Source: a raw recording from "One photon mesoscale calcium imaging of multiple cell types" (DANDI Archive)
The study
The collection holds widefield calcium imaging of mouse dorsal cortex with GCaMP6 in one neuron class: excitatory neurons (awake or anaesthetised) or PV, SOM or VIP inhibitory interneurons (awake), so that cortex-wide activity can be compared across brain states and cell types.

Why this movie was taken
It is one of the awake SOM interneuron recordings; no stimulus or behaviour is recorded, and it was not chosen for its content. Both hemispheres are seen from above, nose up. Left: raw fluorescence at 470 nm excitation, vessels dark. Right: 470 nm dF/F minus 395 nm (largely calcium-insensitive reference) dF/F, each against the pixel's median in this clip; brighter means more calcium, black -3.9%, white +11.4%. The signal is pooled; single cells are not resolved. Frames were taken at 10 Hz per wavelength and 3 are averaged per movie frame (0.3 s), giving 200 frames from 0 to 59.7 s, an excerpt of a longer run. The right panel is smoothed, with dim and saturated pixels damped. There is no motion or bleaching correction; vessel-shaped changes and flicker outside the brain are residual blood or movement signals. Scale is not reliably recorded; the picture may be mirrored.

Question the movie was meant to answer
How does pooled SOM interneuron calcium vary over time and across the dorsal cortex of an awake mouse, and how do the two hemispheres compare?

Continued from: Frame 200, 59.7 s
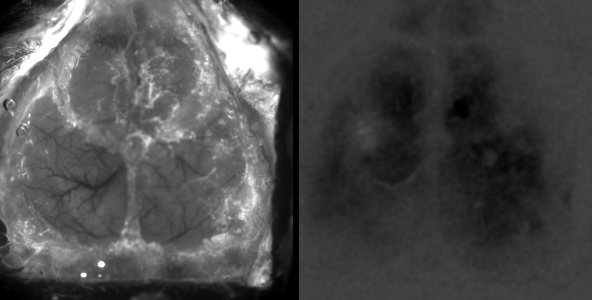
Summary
SOM interneurons inhibit pyramidal dendrites and, in other work, are driven largely by local pyramidal cells, with VIP inhibition and arousal-linked modulation also acting on them. Their pooled calcium here moved among a few recurring regional patterns, often switching within 0.3-0.6 s. Paired anterolateral frontal territories, probably motor cortex, were active at about 0, 13-17, 31-32, 36, 47, 49-52, 55-56 and 58 s. Posterior bursts, reaching probable visual and parietal cortex, came at about 7, 9, 11.7, 18.6-20, 25.5, 27-28, 33.6, 38, 42, 46.5 and 52.8 s, some of them over low frontal calcium. Frontal and parietal cores, probably motor and limb or trunk somatosensory cortex, were active together at 32.4 s. Shared low-calcium states followed activity at 3.3, 22.2, 39.6, 43.5 and 59.1 s. Changing pyramidal drive, linked to movement or arousal, probably moves this inhibition between networks, but neither was recorded. Blood probably contributes little to the fast troughs: the 395 nm reference implied by the raw and corrected signals varies by only about 1% and does not darken as most of them form.

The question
The movie answers this partly. SOM calcium varies over fractions of a second to several seconds and mostly by region: frontal cortex is active over parietal troughs at 13.2 s, frontal and parietal cores are active together at 32.4 s, and most of the cortex is low at 43.5 s. The hemispheres share patterns and timing closely, with correlations of 0.90-0.98 between paired regions and no lag resolvable at 0.3 s. Two other SOM mice and a VIP mouse from the collection match as closely, so this is not special to SOM cells. Amplitude and foci differ: posteromedial calcium swings are about twice as large in one hemisphere throughout, posterior activation was strongly one-sided at 24.9 s before becoming bilateral, a parietal focus rose almost alone at 40.2 s, and the final trough is uneven. One minute from one mouse, without behaviour, cannot establish causes. Slow drift of the reference and the median baseline make trough depths at different times hard to compare.

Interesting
1. Strong frontal and strong posterior activity seldom coincide, in 2 of 200 frames where independence would give about 12, but they are not mirror images: their overall correlation is weak (about -0.2), and they overlap at 12.9, 46.5, 50.7-51.0 and 57.9 s. This could reflect separate drives that usually compete. Confidence in the pattern is moderate, and low for its cause. Recording face and limb movement, pupil and pyramidal calcium together, then silencing motor cortex, would test it.

2. Parietal cores can separate from their surroundings: they stay active as frontal activity drops at 32.7 s, one activates nearly alone at 40.2 s, and one stays low during the 46.5 s burst while its partner recovers. They may receive their own limb or trunk input. Confidence is moderate. Sensory mapping, two-photon SOM imaging and measured haemodynamics would test it.

3. Posteromedial bursts and troughs are both about twice as large in one hemisphere, so a deeper trough and a brighter burst on that side mostly reflect one steady regional scaling, from expression or responsiveness. It is not hemisphere-wide, because motor, lateral and posterolateral cortex scale nearly equally, and departures at 24.9, 27.9 and 52.8 s suggest added regional drive. Confidence is moderate; expression mapping, longer recordings and callosal silencing could separate these.

